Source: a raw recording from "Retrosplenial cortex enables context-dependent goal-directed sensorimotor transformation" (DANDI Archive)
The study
Thirsty head-fixed mice can earn water by licking within 1 s of a 3 ms whisker deflection, but only during one of two background noises, which alternate every 20 trials. Licking after a 10 ms tone is always rewarded. The authors ask how context changes cortical activity between sensation and movement.

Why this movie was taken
It is one of many recordings, not chosen for its content. Awake mouse PB176, left dorsal cortex through the cleared skull, widefield; single cells not resolved. jRGECO1a (line inferred): brighter means more population calcium, but blood volume also alters brightness. One dF/F panel, each pixel's 25th percentile subtracted, -5.7% (black) to +11.4% (white); no haemodynamic, motion or bleaching correction. 200 frames, 0-29.85 s, 0.15 s apart, each averaging 15 raw frames. Pixels are stated as 27.8 µm; picture enlarged 2x. Anterior right, lateral up, midline at bottom; the top right corner is outside the brain and can flicker with movement. Pink noise (whisker not rewarded). Whisker 2.9, 21.0, 27.9 s (first licks ~3.5, ~21.6, ~28.5 s, no water); tone 13.5 s (lick ~14.4 s, water). Other movements not listed. Approximate positions (x from left, y from top, %): whisker S1 (36,42), whisker S2 (34,26), auditory (26,18), tongue/jaw S1 (61,41), tongue/jaw M1 (74,52), anterolateral motor (80,66), whisker M1/M2 (70,81), retrosplenial (43,90).

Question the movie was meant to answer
Does cortical brightness change around the whisker, tone and lick events, where and when, and does it differ between trials?

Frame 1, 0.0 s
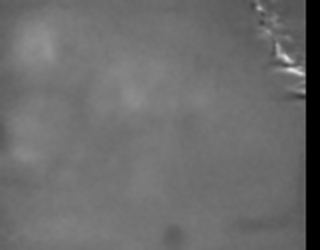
The left dorsal cortex is in a quiet, fairly even state about 3 s before the first whisker deflection. Most areas sit only slightly above their own low reference, with no strong focus in tongue/jaw, anterolateral or whisker motor cortex. Weak patches stand out in posterior cortex, probably visual and temporal areas, and a fainter one lies near the anterior edge of whisker S1. With no listed stimulus yet, these probably reflect spontaneous activity, though local blood volume could contribute. The bright and dark texture beyond the anterolateral edge is outside the brain; it may mean the mouse is moving.

jRGECO1a brightens when calcium enters spiking neurons, so each patch pools many cell bodies and much neuropil. From other work, whisker input travels through brainstem and thalamus to S1 and S2, which project to whisker motor cortex; tone reaches auditory cortex, while tongue/jaw and anterolateral motor areas help plan and drive licking. Licking also returns sensory and arousal signals broadly, so later activity need not be a command.

In pink noise, the whisker cue earns nothing but the tone still pays. The three whisker trials and one tone trial, all followed by licks, will test how sensory input becomes movement, but cannot by themselves show a context effect.

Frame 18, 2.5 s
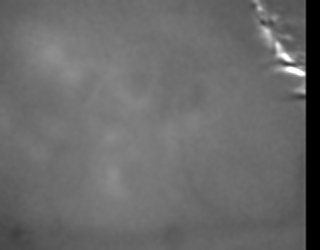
Before any listed stimulus, the sensorimotor cortex goes through a brief spontaneous episode. Small, changing patches around whisker S1 give way by 1.7 s to a broader rise, running from whisker S1 and S2 toward the midline and faintly into whisker motor cortex. At 1.8–2.0 s a compact focus stands out just posterior to the whisker S1 mark, with weaker patches around S2. The rise is strongest at 2.0 s, medial and anterior to whisker S1, probably in limb and trunk somatosensory cortex. By 2.5 s most of it has faded, leaving a weak medial remnant and a posterolateral patch.

The edge outside the brain also brightens by 1.7 s, so the mouse probably moved its body, limbs or whiskers. Self-generated whisking would explain the S1 and S2 foci, and body feedback the medial ones. Thin, dark vessel-like lines and a darker midline strip at 2.1 s suggest that tissue motion or blood volume also contributes.

The first whisker deflection will therefore reach a cortex that has just been active, and a compact S1 focus with S2 patches can arise without a listed stimulus.

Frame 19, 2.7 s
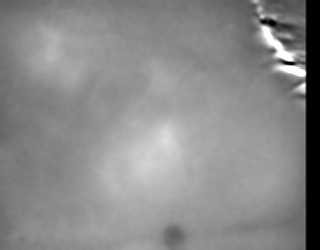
A second, stronger spontaneous episode sweeps the cortex just before the listed whisker deflection. Within one 0.15 s step, population calcium signal rises over nearly the whole hemisphere. It peaks medial and anterior to whisker S1, in probable limb and trunk somatosensory cortex, as a compact lateral focus joined to a broader medial one. The posterolateral patch strengthens and frontal motor cortex brightens diffusely, while whisker S1 and S2 show no focus of their own. That argues against an early whisker response.

The limb and trunk peak resembles the one at 2.1 s, so the mouse probably moved again: body feedback would drive the focus, and arousal the widespread rise. The bright edge outside the brain also intensifies, which fits movement but means tissue shift may add to the signal. Blood-volume changes usually develop more slowly, so calcium probably dominates.

The deflection will therefore arrive on a raised, changing baseline, and only a new focus in whisker S1 or S2 would point to the stimulus.

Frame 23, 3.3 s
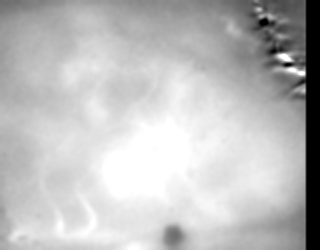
The whisker deflection may now show as a brief sensory response on top of the ongoing movement-like episode. A compact new focus appears by 3.0 s near whisker S1, slightly posterior to its marked position, and peaks at 3.1 s, when a patch brightens at S2. By 3.3 s the S1 focus has faded while surrounding cortex is still rising. The timing fits thalamic input to barrel cortex, and in other mice a whisker deflection excites just these two areas (PMC8285666). Yet foci at nearly the same places, somewhat weaker, appeared at 1.8–2.0 s without a listed stimulus, so the mouse's own whisking could produce this pattern too.

The limb and trunk focus was already strengthening at 2.9 s, and by 3.1 s its core exceeds the display range. Signal spreads through tongue/jaw sensory and motor cortex into anterolateral motor cortex before the reported lick at ~3.5 s. Licking preparation is plausible, but body movement and arousal could produce the same broad rise, so this trial cannot isolate a sensory-to-motor relay. Thin, vessel-like arcs near posterior midline cortex at 3.3 s suggest that tissue motion or blood vessels also contribute.

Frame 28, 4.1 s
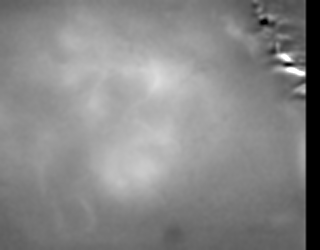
The cortex-wide activation collapses around and after the first lick, leaving two somatosensory areas relatively active. The limb and trunk focus first loses its anterolateral part by 3.5 s, drops sharply by 3.6 s, then fades more slowly. Tongue/jaw and anterolateral motor cortex dim with the rest of the hemisphere, showing no sustained focus after the ~3.5 s lick. Firing has probably fallen, with the calcium indicator's decay smoothing the decline; a delayed rise in blood volume, which absorbs light, could deepen it.

Against this decline, a patch anterolateral to whisker S1 emerges at 3.9 s and persists at 4.1 s. It lies between the marked whisker and tongue/jaw sensory areas, probably in nose or lip cortex, so orofacial touch from unrewarded licking is a plausible source. About 1 s after the deflection, it is too late for the initial whisker response. Branching vessel-like lines that stand out at 3.5–3.8 s warn that motion or blood vessels still contaminate the signal.

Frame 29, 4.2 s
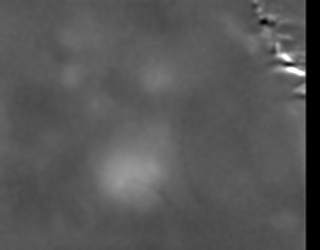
The orofacial cortex quiets while the limb and trunk area stays active, and both changes ride on a sudden drop across the hemisphere. In one 0.15 s step, the patch in probable nose or lip cortex falls by about 6.5% and loses some of its contrast with its surroundings. About 0.7 s after the first lick, this suggests the input driving it has weakened, perhaps because a lick or whisking bout paused. The limb and trunk focus dims too, but now stands out more clearly, so body feedback or local spiking probably continues there. Only faint traces remain near whisker S1 and posterior to S2, and tongue/jaw and anterolateral motor cortex show no focus.

The drop is hemisphere-wide but uneven: about 5–6% across whisker, orofacial and tongue/jaw somatosensory cortex, and half that in frontal and midline cortex. That regional pattern points to a real fall in cortical activity, although jRGECO1a signal in mouse cortex takes about 0.4 s to decay by half (PMC4846379), so the step is steeper than indicator decay readily allows. It is also fast for blood volume. The bright vessel-like lines fade in the same step, so tissue shift probably adds to the fall.

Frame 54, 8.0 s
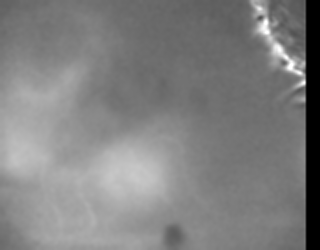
Well after the first lick and with no listed stimulus, the cortex moves into repeated body-related and posterior activity rather than settling. The limb and trunk area stays raised, extends anterolaterally at 4.8–5.4 s, forms a compact focus at 6.0–6.5 s, fades by 7.4 s and then surges at 7.7 s to its strongest level of this interval. Posterior cortex, probably visual areas, peaks three times, near 5.3, 6.4 and 7.8 s, fading in between. The edge outside the brain flares at 5.7–6.2 s and shifts again at 7.5 s as the limb surge begins, so movement and arousal probably drive both areas. Tongue/jaw and anterolateral motor cortex show no focus, giving no sign of renewed lick preparation.

Blood vessels now clearly contribute. Surface branches turn dark from about 4.4 s, 0.9 s after the first lick, and are darkest near 4.5 s while the hemisphere is at its lowest; the midline, probably the venous sinus, is dark by 4.8 s. Several branches then turn bright by 6.0 s. Delayed blood inflow after the earlier activation, followed by its decline or by better-oxygenated blood, fits this course, although tissue shift may add to it. Blood therefore probably deepened the later part of the post-lick drop.

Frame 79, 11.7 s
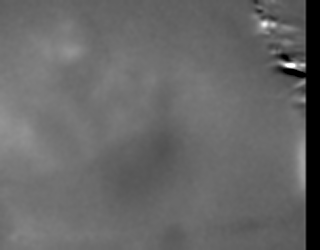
The body-related episode ends and the cortex enters a quieter state with small, local fluctuations. The limb and trunk focus is still strong at 8.6 s, nearly gone by 9.2 s and below its surroundings from 10.5 s. The edge outside the brain loses its flare over the same period and then changes little, so the mouse has probably become still, removing body feedback. That supports the earlier movement interpretation, although delayed blood volume could deepen the dip.

Posterior cortex, probably visual, follows its own course. A rounded patch brightens at 9.9 s, and by 10.5 s the same site is a compact dark spot that mostly recovers by 11.1 s. This reversal is rather fast and local for blood, so a pause in firing after a spontaneous burst is my best guess.

Cortex anterolateral to whisker S1, probably orofacial, rises weakly at 11.1 s, and a small patch lies near auditory cortex at 11.7 s. Both precede the 13.5 s tone, so auditory-area activity alone will not prove a tone response.

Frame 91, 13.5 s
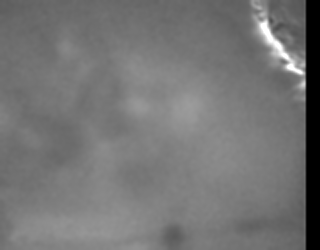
Lateral somatosensory cortex becomes repeatedly active before the tone, while the rest of the body appears still. The bursts do not stay in one place: patches at 12.0–12.6 s lie at the anterior edge of whisker S1, and only at 13.2–13.4 s does a compact focus reach probable nose or lip cortex, near the site active at 3.9–4.1 s. A partner near tongue/jaw S1 flickers too, sometimes as strongly (12.9, 13.4 s). The edge outside the brain hardly changes until then, so small face or whisker movements, or spontaneous bursts travelling across the face map, are likelier than whole-body movement. Posterior cortex, probably visual, swells separately by 12.5 s and fades by 13.2 s.

By 13.5 s, at the tone, the state shifts: signal rises broadly, filling most of the limb and trunk dip, and the outside edge flares. The mouse probably moved, either by chance or startled by the tone. A faint spot near auditory cortex could be an early tone response, but it lies where the stronger spot at 11.7 s appeared. The tongue/jaw focus is not yet evidence of lick planning, since similar activity preceded the tone.

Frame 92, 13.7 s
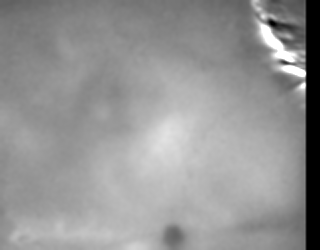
Within one 0.15 s step after the tone, the cortex switches into a widespread active state, led by body areas rather than auditory cortex. Population calcium signal rises over most of the hemisphere and forms a new focus medial and anterior to whisker S1, in probable limb and trunk cortex, while medial frontal cortex, including near whisker M1/M2, brightens diffusely. The separate orofacial and tongue/jaw foci no longer stand out.

This closely resembles the spontaneous episode at 2.7 s, and the edge outside the brain flares more strongly. The mouse has probably moved, perhaps startled or alerted by the tone, with body feedback driving the focus and arousal the broader rise. A small spot also appears just posterior to the whisker S1 mark, the site active at 1.8–2.0 and 3.1 s, although no whisker was deflected; self-generated whisking would explain it. The rise is probably too fast for blood volume, though tissue motion may contribute.

The faint spot near auditory cortex blurs instead of growing, which weakens the case for a tone response there. With the lick still ~0.7 s away, the frontal rise could include preparation, but tongue/jaw and anterolateral motor cortex show no distinct focus.

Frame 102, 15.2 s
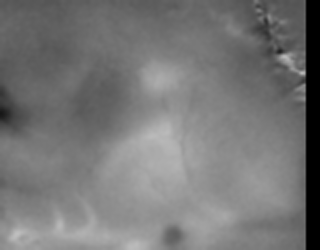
The cortex passes from a body-movement state to a mouth-related one around the rewarded lick. Limb and trunk cortex surges by 14.0 s into two linked foci, perhaps forelimb and hindlimb, dips, recovers briefly at 14.4 s and has lost almost half its signal by 14.7 s. Probable nose or lip cortex, anterolateral to whisker S1, brightens by 14.1 s and is the strongest focus from 14.6 s. It starts before the reported lick at ~14.4 s, so face or jaw movement probably drives it first, with tongue, lip and water contact adding later. The same site rose after the unrewarded lick, so water is not required; the peak is only slightly higher here, but the focus lasts more than 1 s instead of about 0.5 s, as expected if drinking prolongs mouth contact.

Frontal cortex, including tongue/jaw motor areas, rises diffusely before the lick, which fits preparation but also movement or arousal. Auditory cortex still shows no clear focus.

By 15.2 s the orofacial focus wanes and limb and trunk cortex stands out again. Whisker S1 sinks below its neighbours, from reduced firing or local blood volume. The bright vessel arcs near posterior midline appear too quickly for blood flow alone, so tissue motion contributes.

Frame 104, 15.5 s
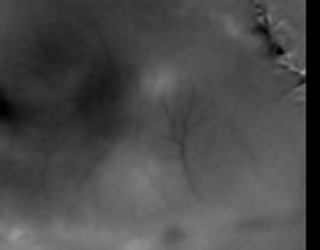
The cortex enters a hemisphere-wide downswing about 1 s after the rewarded lick, probably as firing falls and the delayed blood response to the tone-and-lick activity arrives. Population signal drops in both 0.15 s steps, deepest in whisker S1 and lateral posterior cortex near S2, where it ends far below neighbouring areas. Over the same steps a branching surface vessel, and then finer ones, stand out dark across sensorimotor cortex, as expected if they fill with light-absorbing blood. Vessels darkened at the same delay, about 0.9 s, after the unrewarded lick (4.4 s), so water is not required.

Blood alone would not easily explain the differences between areas. Limb and trunk cortex loses its anterolateral focus by 15.3 s but keeps a broad medial remnant, so body feedback has probably weakened. The orofacial focus dims yet persists, suggesting continued mouth input, perhaps from drinking. The whisker S1 trough could reflect reduced firing or especially strong local blood inflow. The bright posterior arcs disappear within 0.3 s, so tissue shift still contributes.

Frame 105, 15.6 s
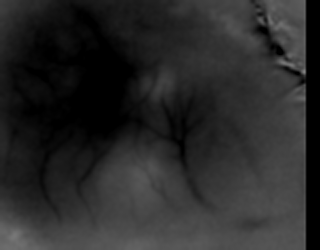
The post-lick downswing deepens sharply, and blood now looks like a larger part of it. Whisker S1, S2 and much of lateral posterior cortex, including the auditory area, merge into one trough that falls below the display range, so its true depth is unknown. Surface vessels darken in the same 0.15 s step: the branching one over sensorimotor cortex strengthens, and two posterior ones stand out along courses from the trough toward the midline. More absorbing blood fits this timing, about 2 s after the tone, making strong local inflow a better candidate for the whisker S1 trough than at 15.5 s. Reduced firing probably adds to it, and the step is steep enough that tissue shift may too.

Tissue outside the brain changes little, which argues against dimmer illumination or a large new movement. Limb and trunk cortex dims but stays above its surroundings, as does the orofacial patch, now crossed by dark vessel lines. Their relative brightness may reflect continuing feedback or simply weaker blood inflow.

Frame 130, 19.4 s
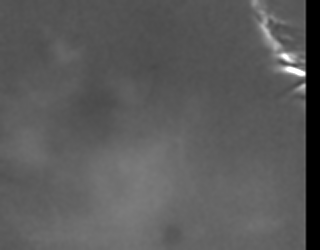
Delayed blood inflow probably contributes strongly to the end of the post-lick downswing, and the cortex then returns to a moderate, even baseline. By 16.2 s the trough takes in limb and trunk cortex, sparing mainly the orofacial patch, a sign of lingering mouth input. Signal then recovers over about 2 s; whisker S1 is back by 18.3 s, while cortex medial and anterior to it, probably forelimb, stays low until about 19 s. In a calcium-insensitive mouse from the same study, the cortex dipped only about 2–3% around two rewarded licks, against more than 7% here, so reduced firing or tissue motion probably shares the trough.

Vessel types now seem to separate. Oblique streaks across whisker and posterior cortex stay dark at 16.8 s, perhaps dilated arteries. Branches draining toward the midline turn from dark to bright between 16.8 and 17.4 s, and the midline itself brightens, so these are probably veins and the sinus. Freshly oxygenated blood flushing the veins could explain this, as it absorbs less red emission.

Small patches near anterior whisker S1 and orofacial cortex rise at 18.1–18.8 s, and posterior cortex, probably visual, by 18.8 s, suggesting renewed local firing. By 19.4 s the vessels fade, broad limb and trunk activity returns, and the outside edge flares, so the mouse is probably moving before the 21.0 s whisker cue.

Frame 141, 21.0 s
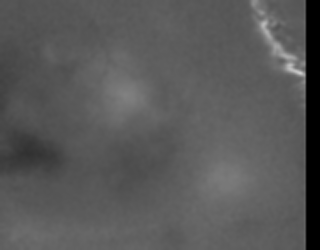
The body-related episode is brief, and activity shifts to whisker-related areas before the second whisker deflection. At 19.6 s limb and trunk cortex and two posterior patches peak within a hemisphere-wide rise. By 20.0 s this has collapsed as the outside edge settles, so the movement probably ended.

Posterior cortex, probably visual, swings from bright to a compact dark spot by 20.4 s, as it did at 9.9–10.5 s. Limb cortex peaked higher yet sinks less, which favours a pause in firing after a burst, though local blood inflow could contribute.

A weak orofacial rise at 20.4 s gives way to a focus at anterior whisker S1 by 20.7 s, before the deflection, so it is spontaneous or comes from the mouse's own whisking. At 21.0 s this focus broadens without clearly strengthening, and a new one appears in frontal cortex just lateral to whisker M1/M2. That could be the earliest stimulus response or self-generated whisking, since the outside edge also flares.

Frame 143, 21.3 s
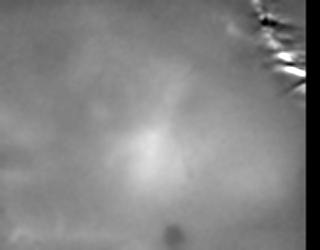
The second whisker deflection may evoke a brief S1 and S2 response, quickly overtaken by body-related activity. At 21.1 s a small focus appears slightly posterior to the whisker S1 mark, with a patch near S2; by 21.3 s only a faint S1 trace remains. The same pairing followed the first deflection at about the same delay, which favours a sensory response. However, it is weaker here than the S1 focus at 1.8–2.0 s, when nothing was delivered, and as weak as the S1 spot after the tone (13.7 s). Self-generated whisking at movement onset therefore remains a real alternative. The anterior S1 focus seen at 21.0 s no longer stands out, so it was probably separate, pre-existing activity.

Frontal cortex lateral to whisker M1/M2 brightens further and then spreads. Because it was active before the compact S1 focus, a simple S1-to-motor relay is not shown.

Limb and trunk cortex lights up at 21.1 s and dominates by 21.3 s, with a strand toward orofacial cortex, while the whole hemisphere rises and the outside edge flares. The mouse probably moved ~0.3 s before its lick, so feedback and arousal are again mixed with any lick preparation.

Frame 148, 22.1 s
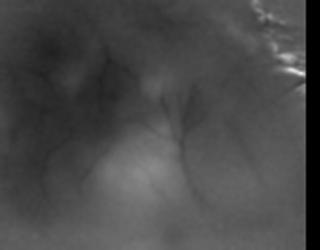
The second whisker trial repeats the earlier lick sequence: body-related activity peaks, mouth-related activity follows, and the hemisphere then drops. Limb and trunk cortex strengthens into two linked foci by 21.6 s, about when the first lick is reported, while frontal cortex rises only diffusely, with no distinct tongue/jaw or anterolateral motor focus. Probable nose or lip cortex, anterolateral to whisker S1, brightens broadly at 21.6 s, dims, then forms a compact focus at 21.9 s. As after the first unrewarded lick, orofacial contact is a plausible driver, and the focus looks weaker than after the rewarded lick.

Whisker S1 and lateral posterior cortex are already falling by 21.9 s, before branching vessels darken at 22.1 s, so reduced firing probably starts the trough and blood inflow deepens it. In that last step the posterior arcs vanish and the outside edge calms, so tissue settling after movement probably adds to the abrupt drop and vessel contrast. Limb and trunk cortex still stands out, suggesting lingering body feedback or weaker inflow there.

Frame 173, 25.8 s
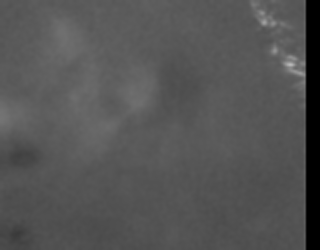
The cortex recovers from the lick-related downswing in about 2 s and returns to quiet, local spontaneous activity before the third whisker cue. Limb and trunk cortex loses most of its signal by 22.6 s as the outside edge calms, so movement feedback has probably ended. Veins draining toward the midline are darkest near 22.2–22.4 s and still dark at 22.6 s; a sensorimotor branch is faintly bright by 23.3–24.0 s. This repeats the delayed blood sequence seen after the rewarded lick.

Posterior cortex recovers first, while limb and trunk cortex stays lowest at 24.0 s. Because that area had been most active, delayed inflow fits, although reduced firing during stillness could contribute.

Small patches then probably reflect local bursts: anterior whisker S1 and tongue/jaw S1 at 24.6 s, with the edge still calm, then limb or trunk cortex at 24.8–24.9 s, when the edge brightens slightly, so a small body movement probably drives it. As the limb burst fades, probable visual cortex darkens broadly by 25.1 s, suggesting another pause in firing. By 25.8 s patches lie near auditory cortex without a tone and in probable visual cortex, beside a compact dark spot.

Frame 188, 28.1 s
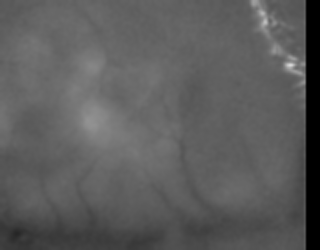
A wave of reduced firing, probably a cortical down state of quiet wakefulness, crosses posterior cortex and rebounds into activity before the third deflection. The dark spot in probable visual cortex grows from 25.9 s and by 26.6 s reaches retrosplenial cortex, while the outside edge stays calm. One 0.15 s step later the visual part is bright, a swing of almost 7%, and by 27.0 s strips in anterior whisker S1 and toward frontal cortex are active. So abrupt a reversal is far too fast for blood, strengthening my earlier firing-pause interpretation. The edge flares only by 27.3–27.5 s, so this rebound seems to precede movement. Draining vessels then darken without any listed lick, perhaps a delayed blood response. Limb and trunk cortex, still low at 27.0 s, peaks at 27.6 s, probably from body feedback.

By 28.1 s, ~0.2 s after the deflection, that focus has faded and compact foci stand near S2 and slightly posterior to the whisker S1 mark. S1 and S2 foci have now followed every deflection at a similar delay, and here without a new edge flare or limb surge. A whisker-evoked response is therefore likely and best separated from movement in this trial, although a similar pair arose without a stimulus at 1.8–2.0 s. The faint brightness near whisker M1/M2 was already present by 27.3 s, so no sensory-to-motor relay is shown before the lick.

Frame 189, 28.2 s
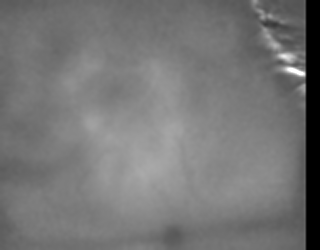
The whisker-evoked response gives way to a widespread active state about 0.3 s after the deflection and 0.3 s before the lick. Whisker S1 keeps only a small remnant at its earlier focus and the S2 patch blurs, mainly because surrounding cortex rises in this single 0.15 s step. The local response is therefore probably waning beneath a shared increase. Limb and trunk cortex brightens into a broad, diffuse area, with a weak strand toward orofacial cortex, much as at 21.3 s but less focused.

Here the limb activity had faded before the S1 and S2 foci appeared, so the order is cleaner than in the first two trials. The cue may have triggered movement and arousal, and the changed pattern outside the brain fits movement. Frontal cortex rises too, but without a distinct tongue/jaw or anterolateral motor focus, so lick preparation remains unproven. The dark vessels nearly vanish, too quickly for blood flow alone, so tissue shift probably contributes.

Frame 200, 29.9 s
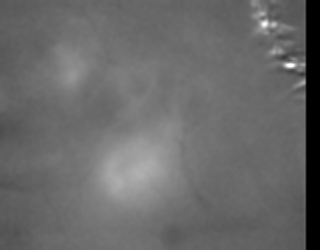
Around the third lick, body and mouth areas fire together; mouth and frontal activity then fades while limb and trunk cortex stays active to the end. At 28.5–28.7 s, when the lick is reported and just after, limb and trunk cortex peaks with an anterolateral strand. Probable nose or lip cortex forms a compact focus at 28.5 s, standing out as strongly as around the rewarded lick. That focus wanes by 28.8 s and is nearly gone by 29.0–29.3 s, much sooner than after water, when drinking could have sustained it. In the first two whisker trials it was most compact about 0.3–0.6 s after the lick, so face or jaw movement, not only tongue contact, probably contributes here.

Frontal cortex also peaks at 28.5–28.7 s, broadly and without a distinct motor focus, so preparation cannot be separated from movement and arousal. The changing outside edge suggests continuing movement, which could sustain limb activity. A posterolateral patch, behind S2, persists without a tone.

The decline is gradual, with faint vessels and no deep trough before recording ends. Across trials, the S1/S2 response repeats, but later timing varies; a single context cannot explain that variation.

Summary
The dorsal cortex moved between quiet, local activity and brief cortex-wide active states that probably accompanied movement. Population calcium signal rose most strongly in probable limb and trunk cortex, including before the first deflection (2.0, 2.7 s), just after the tone (13.7 s), around all four licks and without any listed event (7.7 s). Whisker deflections were followed by small, brief foci near S1 and S2 (3.0–3.1, 21.1, 28.1 s), consistent with thalamic input reaching barrel cortex. A similar pair at 1.8–2.0 s, before any stimulus, shows that self-generated whisking can probably do the same. Broader activity then overtook the foci, probably mixing body feedback, arousal and possible lick preparation. Probable nose or lip cortex became active around licks, both with water (14.1–15.2 s) and without (3.9–4.1, 21.6–21.9, 28.5 s), as expected for mouth movement and touch.

Signal then fell across the hemisphere after the first three licks, most deeply at 15.6–16.2 s, when darkening vessels suggested that blood inflow joined reduced firing. Recovery took about 2–3 s. Between trials, local bursts and pauses continued, and limb and trunk cortex was still raised at 29.9 s.

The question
Partly. Brightness clearly changed around the events. Foci near whisker S1 and S2 followed all three deflections within about 0.1–0.2 s (3.0–3.1, 21.1, 28.1 s), best separated from movement in the third trial. They are not proof of an evoked response: S1 and S2 foci at nearly the same sites arose without a stimulus (1.8–2.0 s), and the S1 spot alone followed the tone (13.7 s). No distinct auditory response to the tone was visible (13.5–13.7 s). Before licks, frontal cortex rose broadly (3.3, 14.0, 21.3, 28.2 s), without a distinct tongue/jaw or anterolateral motor focus, so preparation cannot be separated from movement and arousal. Orofacial activity accompanied every lick. It lasted longest with water, in the only tone trial, but stood out just as strongly at 28.5 s without water. Trials differed in starting state, orofacial timing and later decline. Only pink noise was shown, so context effects cannot be judged.

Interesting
1. Posterior cortex, probably visual, reversed between bright and dark within about 1 s (9.9–10.5, 19.6–20.4, 26.6–26.7 s). The last dark wave spread to retrosplenial cortex, then rebounded by almost 7% in one 0.15 s step. These could be local down states; I am moderately sure. Electrode recordings of spiking and local field potential, with pupil tracking, would test this.

2. Branching vessels darkened about 0.6–0.9 s after the first three licks (4.4, 15.3, 22.1 s), and also at 27–28 s without a lick. Those draining toward the midline later turned bright (clearest at 17.4 s), perhaps as oxygenated blood reached veins. I am fairly sure blood contributes, less sure of vessel type. In a calcium-insensitive mouse from the same study, cortex fell only about 2–3% around two rewarded licks, against more than 7% here, so blood alone probably does not explain the trough. Reflectance imaging at two wavelengths in the same mouse would separate volume, oxygenation and tissue shift from firing.

3. Lateral somatosensory cortex burst repeatedly while the body seemed still (12.0–13.4 s). The bursts shifted from the anterior edge of whisker S1 to probable nose or lip cortex, which rose again before the rewarded lick (14.1 s). This could reflect small face or whisker movements or internally generated activity; I am unsure. High-speed face video and jaw-muscle recording, then silencing this area, would show whether the bursts follow movement or help drive licking.

